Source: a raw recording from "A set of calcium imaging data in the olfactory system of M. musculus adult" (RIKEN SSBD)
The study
The authors use in vivo two-photon GCaMP imaging of sensory neurons, their axon terminals in glomeruli, and mitral/tufted cells, to compare activity during nasal airflow (natural breathing, artificial sniffing or continuous flow) and during odors at several dilutions.

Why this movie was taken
It is one trial of a series pairing valeraldehyde or benzaldehyde (1:100) with periodic or continuous airflow. Here: valeraldehyde, periodic airflow, one artificial sniff per 0.6 s; all inferred from file labels and, for the sniff period, the series' signals. The tissue is olfactory bulb, mitral/tufted cells (dendrites in glomeruli, inferred); GCaMP variant not recorded. Both panels show the same 509 x 24 µm strip. Top: gray fluorescence, lightly smoothed. Bottom: dF/F against the mean of 47-52 s, 4 µm blur: black no change, red +30%, yellow +80%, white +150% or more, blue -25%, cyan -50%. 207 frames, 0.106 s apart, each the mean of 3 scans, cover 47.0-68.8 s of a 76 s recording. Odor onset is not recorded; about 54 s is inferred from other trials, offset unknown. No motion or bleaching correction; detector offset not subtracted.

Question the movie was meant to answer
Does fluorescence along the strip change with the sniff cycle or the odor, and if so where, when and in which direction?

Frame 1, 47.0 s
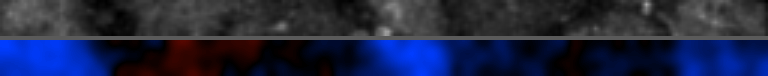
Mitral and tufted cells, the output neurons of the olfactory bulb, probably fill this strip with the dendritic tufts they send into glomeruli. Each glomerulus collects axons from sensory neurons sharing one odorant receptor. Glutamate from those axons, shaped by local inhibitory interneurons, depolarizes the tufts, and the calcium that enters raises GCaMP fluorescence. Olfactory sensory neurons are known to respond to airflow pressure as well as odorants, so sniffing clean air can itself drive rhythmic activity. The trial tests how artificial sniffs every 0.6 s pattern this output, and what valeraldehyde then adds or suppresses.

The cells are probably still receiving odor-free sniffs, and calcium already differs between territories. Broader, brighter patches, likely glomerular neuropil, are separated by dim gaps. Fluorescence in the patches at both ends and near the middle lies below its own 47–52 s mean, by roughly a quarter in the strongest areas, whereas a neighbouring stretch sits slightly above its mean. Because that mean averages several sniffs, the low patches may simply be between sniff-driven calcium peaks, and the raised stretch may follow a different phase. Slow drift or tissue movement could also contribute; a single frame cannot separate these, or show inhibition.

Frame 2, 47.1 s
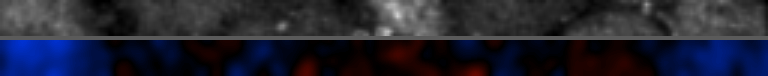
The dendritic tufts in the middle patch have probably just received a burst of sensory input. Their GCaMP signal climbs from about a quarter below the 47–52 s mean to around or slightly above it within 0.1 s. A rise this fast suggests that many processes in one glomerulus were depolarized nearly together, letting calcium in through voltage-gated channels and glutamate receptors. That supports the idea that this patch was low because it lay between sniff peaks.

The territories are not in step. A rounded one toward the right end, now outlined by a dim rim, also rises slightly above its mean, while both end patches recover only a little and stay low. The stretch that was raised falls back toward its mean. Different input latencies or local inhibition could produce such offsets. Bright landmarks hold their positions, which argues against a large sideways shift, but a change in depth remains possible. Repetition every 0.6 s would tie the rise to sniffing.

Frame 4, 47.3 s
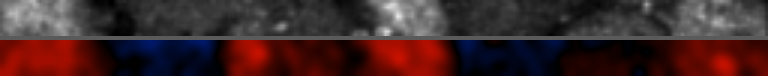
A wave of excitation probably from one sniff is now reaching several glomeruli in turn. The tufts of the middle patch lead, reaching about 20-25% above their mean by 47.2 s and then levelling off, so calcium entry there has probably slowed. Both end patches follow, crossing their mean by 47.2 s and climbing to about 15-20% above it one step later, from well below it at 47.1 s; the right one stays slightly lower than the left. A smaller territory left of the middle patch also switches on in that last step, its neighbours barely changing, as expected if separate glomeruli receive separate receptor inputs.

The stretch beside the left end patch and the one just right of the middle patch instead sit slightly below their mean. Periglomerular or short-axon cells could be inhibiting tufts there, but calcium decaying from an earlier peak would look the same. The rounded territory stays only slightly raised. Stable landmarks and staggered rises make movement of the whole tissue an unlikely sole cause.

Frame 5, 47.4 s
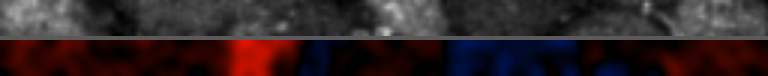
The excitation in the early glomeruli is already ending, while a later one is still building. Tufts of the middle patch, which led the rise, drop from about 30% above their mean to near it in 0.1 s, and both end patches fall to slightly above theirs. Sensory drive there has probably stopped, so pumps and buffers clear calcium faster than it enters; feedback inhibition from periglomerular cells could shorten the burst. Such a quick drop is steep for many GCaMP variants, so a brief change in depth may add to it.

The smaller territory left of the middle patch instead strengthens to somewhat above +30%, with a fairly sharp edge, as expected of one glomerulus with its own latency. The low stretch to its left recovers to about its mean or slightly above, while the stretch right of the middle patch stays low. These opposite changes argue against uniform dimming.

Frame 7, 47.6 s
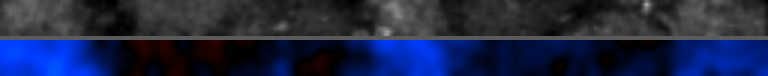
The tufts have now run through one full burst and returned to the trough between sniffs. Calcium is cleared first from the middle patch, which is already well below its mean by 47.5 s. The left end patch falls further over the next 0.1 s, until both sit roughly a quarter or slightly more below; the right end patch also turns low. The late territory left of the middle patch keeps its lag, halving by 47.5 s and only now reaching its mean.

This low pattern closely resembles the one at 47.0 s, about one sniff period earlier, including a faintly raised stretch beside the left end patch. That supports sniff-locked cycling over slow drift, although a second rise is still needed. "Below mean" here probably marks loss of excitation rather than active inhibition, since the mean includes the peaks. The stretch right of the middle patch moves little, so it is probably weakly driven by airflow.

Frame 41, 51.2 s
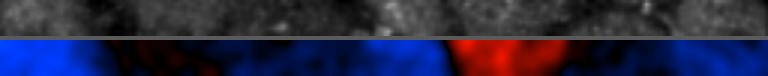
Sniff-locked excitation has persisted across about six sniffs: tufts in the middle and both end patches again peak about 15-20% above their mean at 50.8-50.9 s, then return to the trough by 51.2 s. That supplies the second rise needed, at the same phase, and makes slow drift a poor explanation.

A different kind of activity has joined it. The territory right of the middle patch, about 65 µm wide and plausibly one glomerulus, flares twice. A first burst at 50.2-50.3 s, up to about 35% in its strongest part, starts as the middle patch rises. A second begins at 51.0 s as its neighbours fall and is still about 20% up on average at 51.2 s. I earlier called it weakly driven by airflow; it can evidently respond strongly, though at no fixed sniff phase. Its sharp borders and the stationary landmarks argue against movement.

Such irregular bursts are probably spontaneous: in a trial with continuous airflow the same territory also flares well before any odor response. External tufted cells could lead them, although slice work finds little chemical excitation between tufted cells (PMC8664379), so shared sensory input or electrical coupling may matter more.

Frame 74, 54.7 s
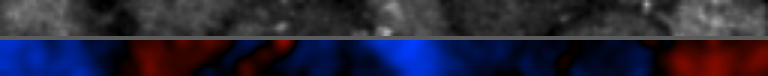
Airflow-locked cycling continues, but calcium in the right end patch now turns up out of turn. Tufts of the left end and middle patches climb to roughly 10-15% above their mean at 54.4-54.5 s and are back in the trough by 54.7 s. The right patch peaks with them at about 13%, sinks to about 5% at 54.6 s, then rises again to about 11% while the others fall. At this phase it was below its mean one sniff earlier, and at the matching troughs of 47.6 and 51.2 s. A fresh rise, rather than a slow decay, suggests new input: valeraldehyde may be reaching sensitive receptors near the inferred onset, but one odd cycle could also be spontaneous.

The burst right of the middle patch ended by 51.6 s and only a weak one, about 10%, followed at 53.8 s; the territory is otherwise near or slightly below its mean. That favors transient, probably spontaneous events over a lasting odor response. The late territory left of the middle patch stayed about 10% low for nearly a second from 52.4 s, so its activity is not simply sniff-locked either. The stretch beside the left end patch keeps cycling in opposition, raised in troughs and slightly low at the others' peaks. Longer-latency input or inhibition followed by release could explain this.

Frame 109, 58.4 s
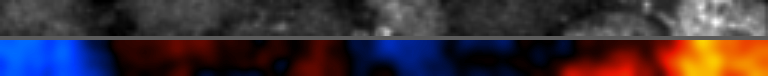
The mitral and tufted cells are now in a different, probably odor-driven state. It began abruptly at 54.8 s: right-patch tufts jumped from about 10% to 65% above their mean in 0.1 s, while the left end was in its trough, and stayed above about 55% for 0.9 s. The first volley then spread. The rounded neighbor and middle patch reached about 40-50%, the late territory left of the middle briefly about 75%, and the irregular territory right of the middle about 25%. Most of that breadth was short-lived: the late territory was near its mean by 55.9 s, and middle-patch peaks shrank from about 50% to 20%. Lateral inhibition or fading input could trim later sniffs.

What remains is pulsed. The right patch reaches about 80% at 57.9-58.0 s, falls to about 10% by 58.3 s, then surges again; the rounded territory cycles with it, up to about 30%. The right patch's timing has also reversed: it used to trail the middle patch by about 0.05 s and now leads it by as much. Stronger odor drive shortens mitral/tufted latency in other recordings, by some 20 ms (PMC6306510). Odor arriving in its own pulses could set this phase too, since the patch pulses at the same times in a trial with continuous airflow.

The left end moves the other way, peaking only about 5-10% up and sinking to 25% below its mean. Lateral inhibition or weaker input could explain this; the middle patch's largely preserved swing argues against uniform bleaching.

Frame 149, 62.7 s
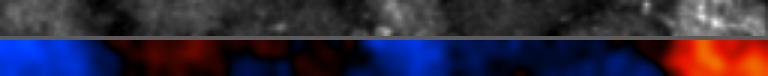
The odor state has probably ended, and one glomerulus has resumed without it. Right-patch tufts pulsed to about 80% above their mean through 60.4 s, then fell silent: from 60.8 to 61.4 s the whole patch stays near or below its mean, reaching about 18% below. Airflow continued, because the left end and middle patches still rise at 61.1 s. In a trial with continuous airflow, pulses of this patch stop at the same moment, which suggests that valeraldehyde delivery ended near 60.8 s.

The patch then returns, about 65% up at 61.6-61.7 s and about 95% at 62.3 s, falling to about 20% by 62.6 s before starting up again. This is probably an after-response, from residual odor or persistent receptor and circuit activity; sensory glutamate signals that outlast the odor are known in some glomeruli (PMC8059884). Each sniff cuts it into pulses, and it now rises together with its neighbors, having lost its earlier lead.

The rounded neighbor follows the odor more closely: it pulsed until 60.4 s, stopped with the right patch and has not come back. As the right patch fell silent, the irregular territory right of the middle flared to about 30% for 0.3 s, spontaneously or on release from inhibition. Middle-patch peaks sink from about 17% to their mean or slightly below, with troughs near -30%. The rounded and right-of-middle territories dip only a few percent when quiet, so bleaching is a poor explanation and inhibition or reduced input more likely.

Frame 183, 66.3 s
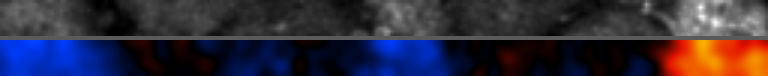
Mitral and tufted cells in the dominant glomerulus remain strongly driven, probably in an after-response rather than by fresh valeraldehyde. Right-patch tufts peak at about 95-105% above their mean on nearly every sniff, reaching 100% at 65.9 s, and decay to roughly 20-30% in each trough. Calcium is therefore not fully cleared before the next sniff adds more; sustained mitral/tufted firing or slow GCaMP decay could cause that carry-over. In the trial with continuous airflow this patch is also raised over these seconds, but as a smooth plateau of some 40% or less that slowly declines. Odor thus seems to leave the glomerulus excitable or still lightly stimulated, and here each airflow pulse turns that into a burst.

The territory right of the middle patch flares again at 64.9-65.1 s, to about 35% on average, with neighbors in their trough, and weakly at 66.1 s. These bursts resemble those before odor and probably remain spontaneous.

Middle-patch tufts still follow the sniff but peak at or slightly below their mean and sink to about 25-30% below it. The left end reaches up to 10% up, as before, which argues against uniform bleaching and leaves local inhibition or reduced input as candidates. The rounded neighbor is back to a rhythm of only a few percent, and the stretch beside the left end keeps its opposed phase.

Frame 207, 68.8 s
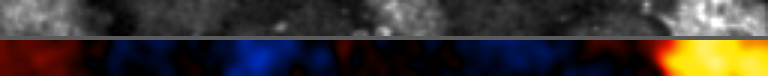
The dominant glomerulus is still firing in pulses at the end of this excerpt, about 8 s after the probable end of odor delivery. Right-patch tufts reach roughly 90% above their mean at 68.2-68.3 s, sink to about 20% by 68.6 s, then rebound to about 60% within 0.1 s and 90% by 68.8 s. Troughs throughout this stretch lie between about 20 and 30%, so the carry-over of calcium between sniffs is steady. The after-response has faded little, from peaks near 100% to about 90%.

Two brief local events ride on the rhythm. The territory right of the middle patch flares weakly, about 15%, at 66.7-66.9 s, and the late one to its left bursts to about 30% at 67.3-67.4 s. Both act at times their neighbors do not, as expected of glomeruli with their own intrinsic or sensory drive.

Middle-patch tufts jump from about 25% below their mean to near it by 68.7 s, a step ahead of the left end, so airflow latencies are intact. The stretch beside the left end is again raised in their trough. The late territory is still low as they peak.

One output channel is thus amplified while others keep a sniff rhythm, the middle patch at a lowered level. Valeraldehyde probably triggered this, but the stimulus record is missing, and residual odor cannot be told from lasting circuit or receptor activity.

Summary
Mitral and tufted cells gather receptor-specific input through dendritic tufts in glomeruli, where sensory glutamate and local inhibition set their calcium. Before any clear odor effect (47-54.6 s), tufts in the middle and both end patches rose and fell every 0.6 s, typically 10-20% either side of their mean. They were staggered: the middle led the end patches by about 0.05 s, and the stretch beside the left end was high in their troughs. The territory right of the middle flared irregularly, at 50.2, 51.0-51.4 and weakly at 53.8 s.

At 54.8 s the right glomerulus switched on abruptly, after a small out-of-turn rise at 54.7 s. The first volley also recruited its rounded neighbor, the middle patch and, briefly, the late territory left of it. The right patch stayed high for about 0.9 s, then pulsed until 60.4 s, now leading the others; its neighbor pulsed with it. Both stopped by 60.8 s. The right patch alone returned from 61.5 s, in step with airflow, and kept reaching about 90-105% to the end, while the middle patch cycled at a lowered level.

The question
Yes for where, when and direction. The sniff cycle moves the middle and end patches up and down, with one neighboring stretch in opposition. A trial with continuous airflow lacks this rhythm before odor, so pulsed airflow drives it. A change consistent with odor raises the right patch and rounded neighbor from about 54.8 to 60.8 s, with a brief wider onset, and lowers the left end's peaks. A repeat trial shows the same sequence. Under continuous airflow the right patch gives ten pulses at nearly the same times, then stops, so the odor was probably pulsed and ended near 60.8 s. The later rise is therefore probably an after-response, pulsed here by airflow; with continuous airflow it is a smooth, smaller plateau. What stays unsettled is the stimulus itself, since no valve times are recorded and no blank trial is available. Bleaching is a poor explanation, because quiet territories stay within about 5% of their mean; small depth changes cannot be fully excluded.

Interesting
1. The right glomerulus pauses at 60.8-61.4 s, then gives one weaker pulse and a lasting after-response. The pause spans the whole patch, recurs in the repeat and with continuous airflow, and occurs while other patches still follow the sniff, so it is not a lapse in airflow. Odor offset followed by transient inhibition or a fall in input is likely. Residual odor and persistent receptor or circuit activity both remain possible sources of the return. Recording valve and odor concentration, and imaging sensory axon terminals, would separate them.

2. The first odor cycles nearly merge and recruit many glomeruli before sharper, narrower pulses appear. Inhibition may need about a second to carve the response, or receptor drive may begin as a surge. The pattern recurs in the repeat, and the dip between the first two pulses is also shallow with continuous airflow. Imaging axon terminals, or blocking GABA receptors, would test it.

3. The territory right of the middle patch flares at irregular times, including 50.2, 51.0, 60.8 and 64.9 s, usually alone. It does so with continuous airflow too, so the sniff is not needed. Intrinsic bursting led by external tufted cells is possible, but slice work finds little chemical excitation between tufted cells (PMC8664379). Long odor-free recordings with sensory input silenced would test it.

